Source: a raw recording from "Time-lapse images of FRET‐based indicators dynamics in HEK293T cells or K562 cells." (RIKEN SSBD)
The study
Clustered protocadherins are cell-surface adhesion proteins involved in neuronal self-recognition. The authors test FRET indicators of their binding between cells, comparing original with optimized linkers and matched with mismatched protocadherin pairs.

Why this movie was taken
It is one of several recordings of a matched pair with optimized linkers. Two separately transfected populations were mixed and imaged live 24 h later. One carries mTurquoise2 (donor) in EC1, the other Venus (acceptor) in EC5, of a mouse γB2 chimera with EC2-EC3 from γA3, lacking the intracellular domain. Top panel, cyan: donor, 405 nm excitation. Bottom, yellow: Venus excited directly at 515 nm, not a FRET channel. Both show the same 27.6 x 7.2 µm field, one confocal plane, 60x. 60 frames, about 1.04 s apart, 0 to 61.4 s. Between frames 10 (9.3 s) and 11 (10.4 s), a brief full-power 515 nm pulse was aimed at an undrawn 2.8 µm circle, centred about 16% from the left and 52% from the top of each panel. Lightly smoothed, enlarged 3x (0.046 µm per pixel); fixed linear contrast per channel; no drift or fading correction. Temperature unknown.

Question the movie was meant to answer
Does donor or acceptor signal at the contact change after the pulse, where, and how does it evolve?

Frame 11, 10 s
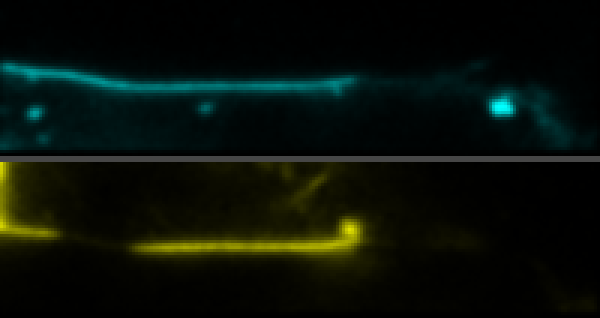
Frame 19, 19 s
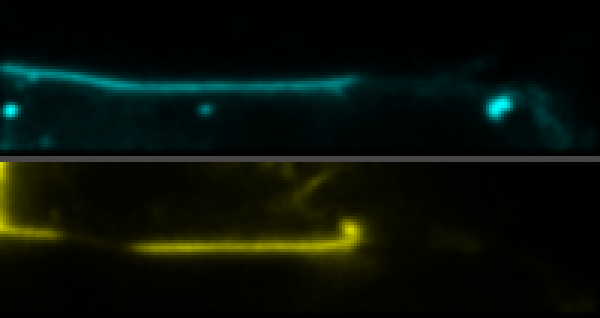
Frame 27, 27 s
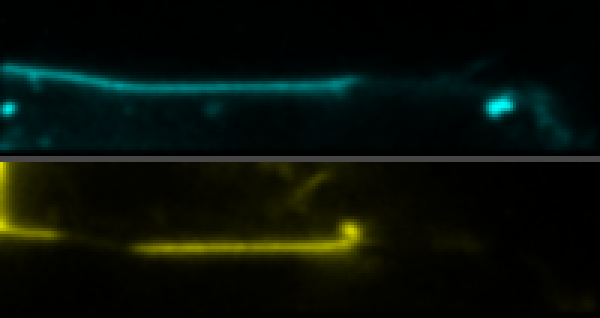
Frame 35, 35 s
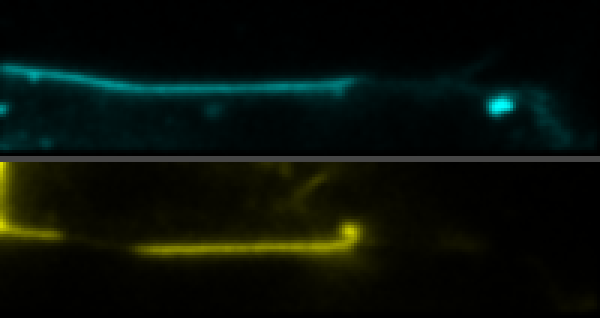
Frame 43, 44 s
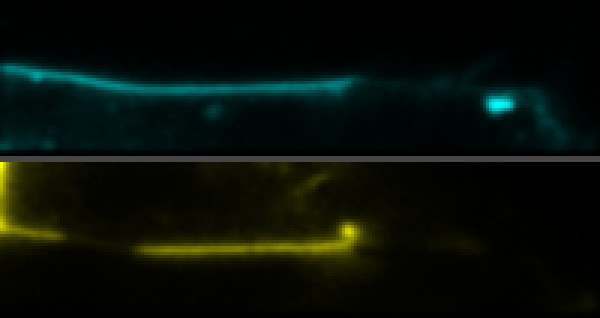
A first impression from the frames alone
The slow fall of the donor rise may be the rest of the contact losing FRET, not restored quenching. The notes report that the relative donor rise eases from about 15% to 9-10% while Venus does not return and unbleached Venus fades by a quarter or more. The summary credits donor fading and contact movement. A simpler account uses the notes' own numbers. If a 90% Venus loss raises donor by 15%, and donor brightness falls linearly with intact Venus, full efficiency is about 14%. A 25-30% Venus loss outside the gap would then unquench that reference by about 4-5%, so the relative rise should end near 10%, as seen. Approximate linearity would fit mainly one acceptor per donor. A lattice with several acceptors in range of each donor should lose FRET sublinearly as acceptors disappear. The imaging fade could therefore serve as an unplanned titration of acceptor stoichiometry.

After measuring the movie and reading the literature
Imaging fade may explain the easing donor rise
After the acceptor is bleached in one spot, the donor's relative brightening eases by a few percent over 50 seconds; the size and direction fit slow loss of energy transfer in the comparison stretch in all four matched movies, but no single movie shows it clearly above its own noise and it cannot count acceptors per donor.

First, what is missing. The claim needs a donor-only contact, graded bleaching of one contact or donor lifetime; none exists here. The nearest control, mismatched pairs, is a clean negative in 0 of 2 movies: one fades by a quarter or more and gives 4.4±3.5%, the other moves too much. A placebo run on unbleached contact alone shows windows differing by up to 5 points, as much as the effect.

When Venus is bleached at a matched protocadherin contact, mTurquoise2 brightens because FRET is lost. The first reader noticed that this brightening, measured against the rest of the contact, eases later, and proposed that the rest is itself losing FRET as imaging light bleaches its Venus.

The easing is seen, but smaller and noisier than stated: from 15% to about 11-13%. Gap Venus barely returns, while unbleached Venus drops from 0.95 to about 0.73, as does Venus away from the contact. Donor falls 5.4% in the gap, 2.3% in the far contact and 5-10% in three acceptor-poor areas, the order expected if the reference is being unquenched; a second estimate of one such area disagrees (+1.3±1.4%). The main movie gives 3.2±2.2% against 3.6% predicted. Different donor fade rates in the two stretches fit as well.

With stable references, 4 of 4 matched movies agree in sign, pooled 3.0±0.9% against 4.8% predicted. No movie alone is decisive, and two other references in these movies rise by 7% and 20%. I hold reference unquenching as the likeliest main contributor in these four contacts (about 65%); its cause is inferred. Uneven fading and movement are the serious rival.

The larger claim, that the fade titrates acceptors per donor, fails. At 15% efficiency, one and eight acceptors predict reference rises of 4.8 and 4.3% (all donors engaged), closer than the error.

The graded gap edges looked a better titration. The donor rise there is 0.70-0.78 of linear in 3 of 3 matched contacts, but only 1 of 3 survives changes of background and a one-pixel channel shift, and models at this efficiency do not easily reach it. I leave it as a weak lead.

The source paper (PMC8593154) uses ten frames either side of the pulse within the bleached circle, so this slow effect hardly touches its efficiencies. The nearest known result is PMC5607329, where acceptor bleaching raises mTurquoise2 in tandem fusions; the linear correction is standard (PMC2571114). Little new remains beyond the setting.

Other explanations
1. Uneven donor fading, focus, contact movement or membrane texture. For: ridge moves about 1 raw pixel; placebo windows range over 5 points; separate fades fit equally well; two matched references drift by 7-20%. Against: same sign in 4 of 4 matched movies with stable references. About 30% as the main cause, and certainly contributing.

2. Faster bleaching of unquenched donors. FRET is known to alter bleaching rates (PMC5607329). Against: at E near 0.15 and a fade of 5-7% this gives only about 1% (inference). Minor.

3. Restored quenching by intact Venus entering the gap. Gap Venus rises only 0.02, worth about 0.3% of donor at slope 0.17. Under 5%.

4. Exchange of unquenched donors with neighbours. Late fits of donor edge width are too loose to show or exclude broadening. Under 10%.

5. Titration reads one acceptor per donor. Not supported: at E=0.15 and 73% Venus the predicted rise is 4.8% for one acceptor, 4.5% for two, 4.3% for eight with all donors engaged, and 2.9-3.6% for two to eight with 30% engaged, against an error near 2%.

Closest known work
Nearest: PMC5607329 (opened, passages). mTurquoise2-acceptor tandem fusions under continuous light show donor rising as acceptor bleaches, with a warning that unequal bleaching gives false FRET changes. Same donor and mechanism; differs in being intramolecular and whole-cell. What is left as new: only that the same effect may make the gap/reference ratio drift in a between-cell protocadherin contact.

PMC2571114, AccPbFRET (opened, passages): states, citing van Munster, that FRET efficiency is proportional to remaining acceptor if there is at most one acceptor per donor; corrects for partial acceptor bleaching and donor fading. This is the first reader's algebra.

PMC8593154 (opened): the source assay; unbleached contact not analysed.

PMC11830823 (opened, passages): γB4 lacking the intracellular domain forms ordered zigzag arrays; relevant to the lattice premise, no FRET.

PMC4375440 (opened, passages): FRET stoichiometry by lifetime phasors, a suitable method for the question.

PMC8160235 (opened, passages): acceptor bleaching plus lifetime for three fluorophores; no matching analysis in passages read.

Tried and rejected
Local donor background beside the contact: a vesicle at columns 62-67 created a false 20% rise in the near stretch. Fixed boxes on acceptor-poor donor: rough guides only, vesicles move. Tracked dim membrane: conflicts with the box. Second references in 190417_03 and 190417_01: set aside as unstable (+7%, +20%), a choice made after seeing them and reported in the pool. Time-only joint fits: formal errors too small, since spatial variation dominates. Counting acceptors from the fade: models differ by less than the error. The literal refutation 'gap donor falls faster than elsewhere' is met against the contact, but the hypothesis itself predicts that; against box-measured acceptor-poor donor the gap does not fall faster.
Data processing: frames are 8-bit, contrast-set with black level near background, and lightly smoothed; I used every frame and one pixel per 3x3 block. A fixed linear display cannot create a time-dependent change, but drift, focus and unfollowed texture could. Choosing the reference window can change the answer by up to 5 points in the main movie. At the edges, channel offset or unequal blur could produce part of the nonlinearity.

